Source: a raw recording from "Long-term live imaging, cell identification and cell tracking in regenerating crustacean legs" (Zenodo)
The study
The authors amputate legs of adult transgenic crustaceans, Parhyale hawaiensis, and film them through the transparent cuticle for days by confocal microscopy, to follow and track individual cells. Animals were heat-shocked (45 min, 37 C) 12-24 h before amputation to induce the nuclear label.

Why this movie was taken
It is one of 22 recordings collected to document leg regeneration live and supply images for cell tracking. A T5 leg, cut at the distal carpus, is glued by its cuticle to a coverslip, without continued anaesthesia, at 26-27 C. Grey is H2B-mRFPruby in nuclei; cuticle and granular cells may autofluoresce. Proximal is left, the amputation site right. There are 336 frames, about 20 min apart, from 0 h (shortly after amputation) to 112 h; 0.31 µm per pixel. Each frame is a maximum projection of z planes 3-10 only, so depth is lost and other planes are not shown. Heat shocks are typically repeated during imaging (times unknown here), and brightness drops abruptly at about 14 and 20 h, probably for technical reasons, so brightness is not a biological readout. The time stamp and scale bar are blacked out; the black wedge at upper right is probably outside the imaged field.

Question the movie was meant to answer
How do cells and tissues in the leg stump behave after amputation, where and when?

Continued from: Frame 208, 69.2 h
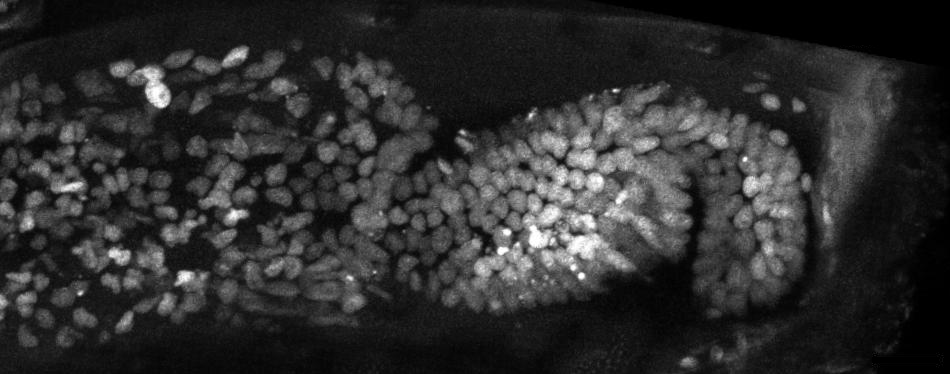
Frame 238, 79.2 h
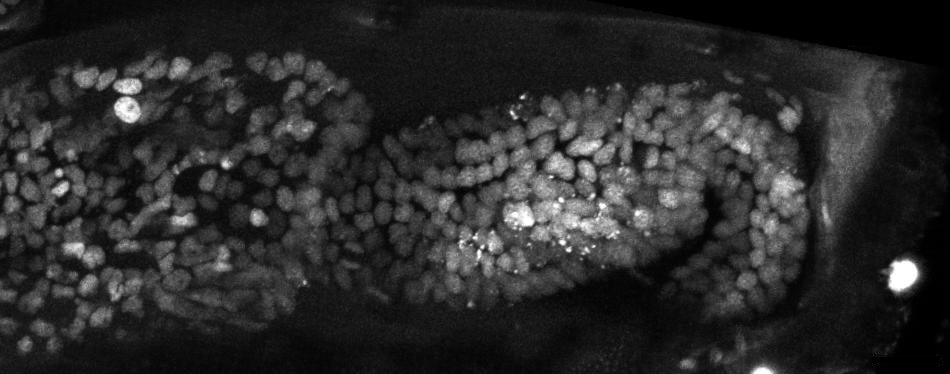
The regenerating leg is lengthening and bending within the confines of its scab and old cuticle. The tip stays put while the proximal constriction retreats fairly steadily by almost 20 µm, so the part distal to it gets longer. The bright far-proximal nucleus retreats only about 10 µm, so the stump is not simply sliding back; growth against a fixed end may push and compress the older tissue, or that tissue may retract and make room.

The cleft changes from a nearly straight slit to a curve, mainly after 74 h, as its proximal wall bulges and the thinning distal lobe curls back around it. Unequal growth or cell-shape change across the fold could do this. By 79.2 h, nuclei in the mid-region line up in files beside a dark lengthwise groove, perhaps another fold or an internal boundary, though a focus shift could reveal it.

Proliferation continues throughout the regenerate. Anaphase pairs appear near its base at 71.2 and 71.9 h, on the outer edge of the tip at 72.5 h, along the flanks and cleft wall at 72.9 and 74.2 h, in the hooked lobe at 77.2 h and in the mid-region at 78.9 h. Their axes vary, so division adds cells without one obvious direction of growth. Dense bodies give way to many smaller specks within the epithelium, consistent with dying cells fragmenting and being cleared. The intensely bright spheres beyond the scab are probably foreign organisms or debris, not leg cells.

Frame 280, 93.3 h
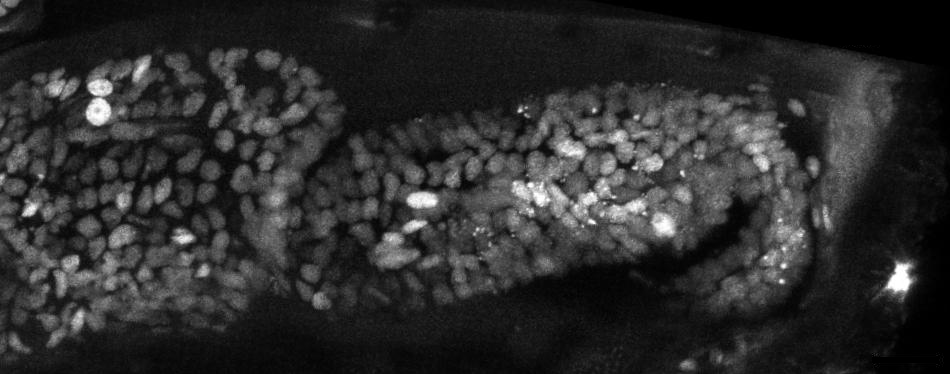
The regenerating leg seems to be passing from bulk growth to sharpening its parts. The push-back slows and stops: the paired bright proximal nuclei retreat about 9 µm by 88.6 h and then hold still. The rounded stump tissue behind the constriction retreats too, then recovers slightly. The sparse, tapered neck has become a broader, crowded part with a crisp curved border against that tissue, as expected of a forming joint or fold. Proximal nuclei become more evenly spaced from about 88 h, although a focus shift could contribute.

At the tip, the cleft's inner end shifts several micrometres distally and the hook loosens, so the folded lobe is still reshaping. Specks dwindle in the mid-region, while compact bodies become prominent in the lobe around 88.6 h, then look smaller and scattered; cell death or clearance probably continues there. Large bright nuclei emerge in the interior from about 89–90 h, as the nuclear label brightens across the leg; they may carry newly induced label or be internal cells moving into view. In the gap under the scab, one oval nucleus slides about 8 µm by 88.6 h and stops, probably a haemocyte outside the epithelium.

Division becomes rarer but does not stop: chromatid sets separate in the regenerate at 80.6, 85.9 and 91.9 h.

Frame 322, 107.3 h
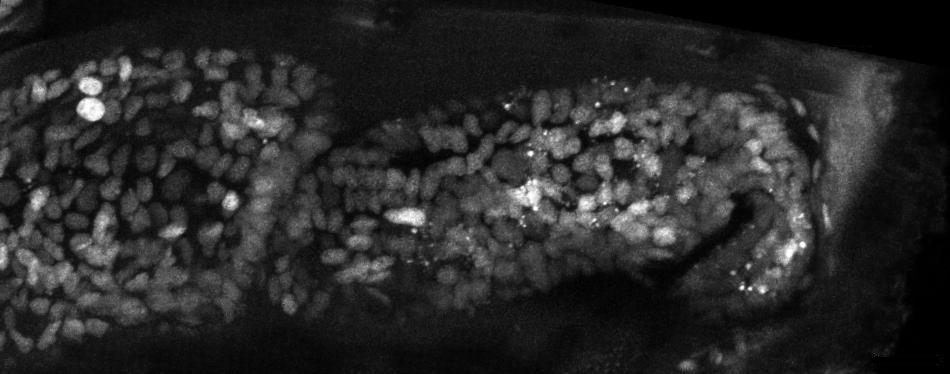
The regenerating leg keeps its overall form while its interior becomes more ordered. In the mid-region a lengthwise dark slit opens by 95.6 h and persists. By 105–107.3 h a nearly single-file chain of nuclei lines it, with neatly stacked rows proximally. This makes a real internal boundary likelier than a focus shift, perhaps an infolded epithelium or the edge of a haemolymph channel. The hooked lobe and its cleft hardly change, while the constriction retreats about 5 µm and the paired proximal nuclei about 3 µm, so the push-back has slowed rather than stopped.

Cells now divide in the older tissue behind the constriction. One forms a plate at 94.6 h and separates at 94.9 h; two more are in anaphase at 99.3 h and another at 99.6 h. The stump is therefore not merely displaced by the regenerate but adds cells of its own; whether these are epidermal or internal is unknown.

One bright internal nucleus shuttles along the leg: about 15 µm distally by 95.6 h, back and forth by 10 µm or more, sometimes within 20–40 min, then some 20 µm proximally after 105 h. Its neighbours do not follow, so it is probably a motile cell, such as a haemocyte.

Cell death or clearance continues. Round dense bodies in the mid-region at 98–100.3 h give way to fine specks, and compact bodies become prominent in the lobe from about 100 h.

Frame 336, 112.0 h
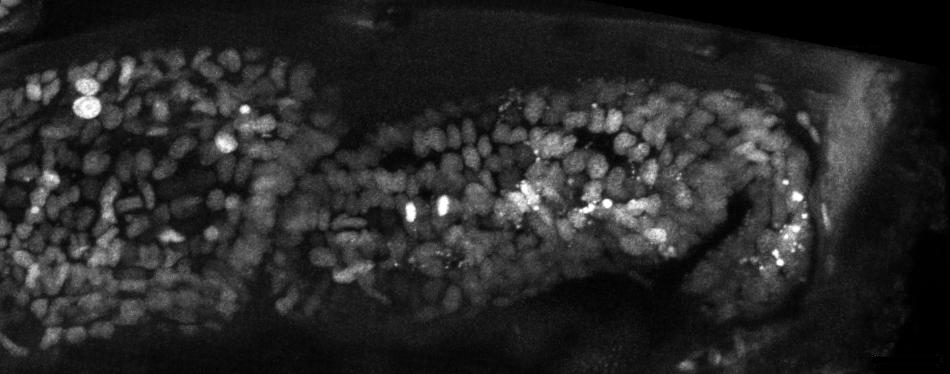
The regenerating leg still contains proliferating cells as late as 112 h. The bright internal nucleus that had been shuttling glides about 11 µm distally between 108.0 and 109.0 h, then nearly stops. Its chromatin is coarse and clumped by 111.3 h, a plate across the leg axis by 111.7 h, and at 112.0 h two compact bars face each other about 10 µm apart at the same site: late anaphase, separating along the leg axis. My haemocyte reading of this cell now looks less secure. In other Parhyale legs, mesodermal cells inside the regenerate proliferate and send out active filopodia [PMC5079749], so an internal progenitor, perhaps of muscle, could also move and divide, although haemocytes can divide too. A second, fainter pair of parallel bars separates in the mid-region at 108.7–109.0 h, so this is not the only late division.

Near the constriction, a bright body moves about 16 µm distally by 109.0 h and is ring-like at 109.7 h; a fragmented cluster then appears about 18 µm further back and disperses. This is probably a phagocyte carrying debris, though continuity between frames is uncertain. Compact bodies persist in the hooked lobe, suggesting continued cell death or clearance. The lobe, cleft and mid-region slit barely change, so the leg's overall form is holding while cells inside still turn over.

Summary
The stump rebuilds a leg tip by sealing the wound, expanding its epidermis and folding the new tissue inside the old cuticle. From 2 to 20 h, cells crowded behind the cut, moving individually and in bursts. They were probably haemocytes mixed with epidermal cells, which H2B cannot separate. A few scattered cells divided in the first day, the earliest entering mitosis at 9 h and separating at 11.7 h, more than 200 µm from the cut; another divided beside the wound at 19.4 h. Between 28 and 35 h, a crowded band of nuclei drew away from the scab; by 38–44 h it was a palisade with an unbroken outline, probably closed wound epidermis. Divisions were most frequent in this epithelium at about 44–59 h, remained common through the folding to about 79 h, and then became sparser, some of them in the older stump tissue at 95–100 h. A notch at 56.5 h deepened into a cleft by 64–69 h, giving a hooked distal lobe and a constricted base. The regenerate then lengthened proximally until about 88 h, after which its overall form largely held while internal boundaries sharpened. Probable cell death and clearance recurred throughout, and one internal cell was in anaphase at 112 h.

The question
The movie answers it partly. When and where cells behave differently is clear: migration dominates near the cut in the first day (13.7 h), living tissue separates from the scab by 35.1 h, proliferation concentrates distally (anaphase at 58.8 h) and continues alongside folding and elongation (58.8 to 112.0 h). Proximal tissue is not passive: it holds the earliest divisions, is later displaced, and divides again at 95–100 h. The order of a nearly quiescent phase, an abrupt burst of distal division and then morphogenesis with continuing division matches other Parhyale legs [PMC5079749], and a T4 leg from the same dataset also goes from crowding to palisade, cleft and hooked lobe. Wound closure is strongly suggested, at 35–44 h, but unproven because only some planes are shown. Cell types, lineages, segment identities and exact division rates remain unresolved: H2B marks all nuclei alike, anaphase often lasts a single frame, and there is no uncut control.

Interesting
1. The regenerate lengthens backward. From 58.8 to 112 h its tip stays by the scab while the constriction retreats roughly 50 µm and far-proximal nuclei about 30 µm. Proximal tissue in other Parhyale legs retracts after detaching from the cuticle, making room for growth [PMC5079749]; confined growth could also push it back. I am confident of the displacement, less of the cause. Blocking proliferation, or cutting proximal attachments, would separate these.

2. Compact, probably apoptotic bodies recur in the folding tissue and gather in the hooked lobe at 112 h. Similar bodies appear in the T4 leg, and apoptosis accompanies this phase in other recordings [PMC5079749]. Death may sculpt the lobe or remove stressed cells, and heat shock or imaging could cause it. Confidence is moderate for death, low for a role. Caspase staining of unimaged regenerates and caspase inhibition would test this.

3. An internal nucleus shuttles by 10–20 µm from about 93 h, stops, condenses at 111.3 h and is in anaphase at 112 h. It could be a muscle progenitor or a haemocyte. The division is certain, the continuity likely, the identity unknown. Denser tracking followed by staining for muscle and haemocyte markers would identify its daughters.

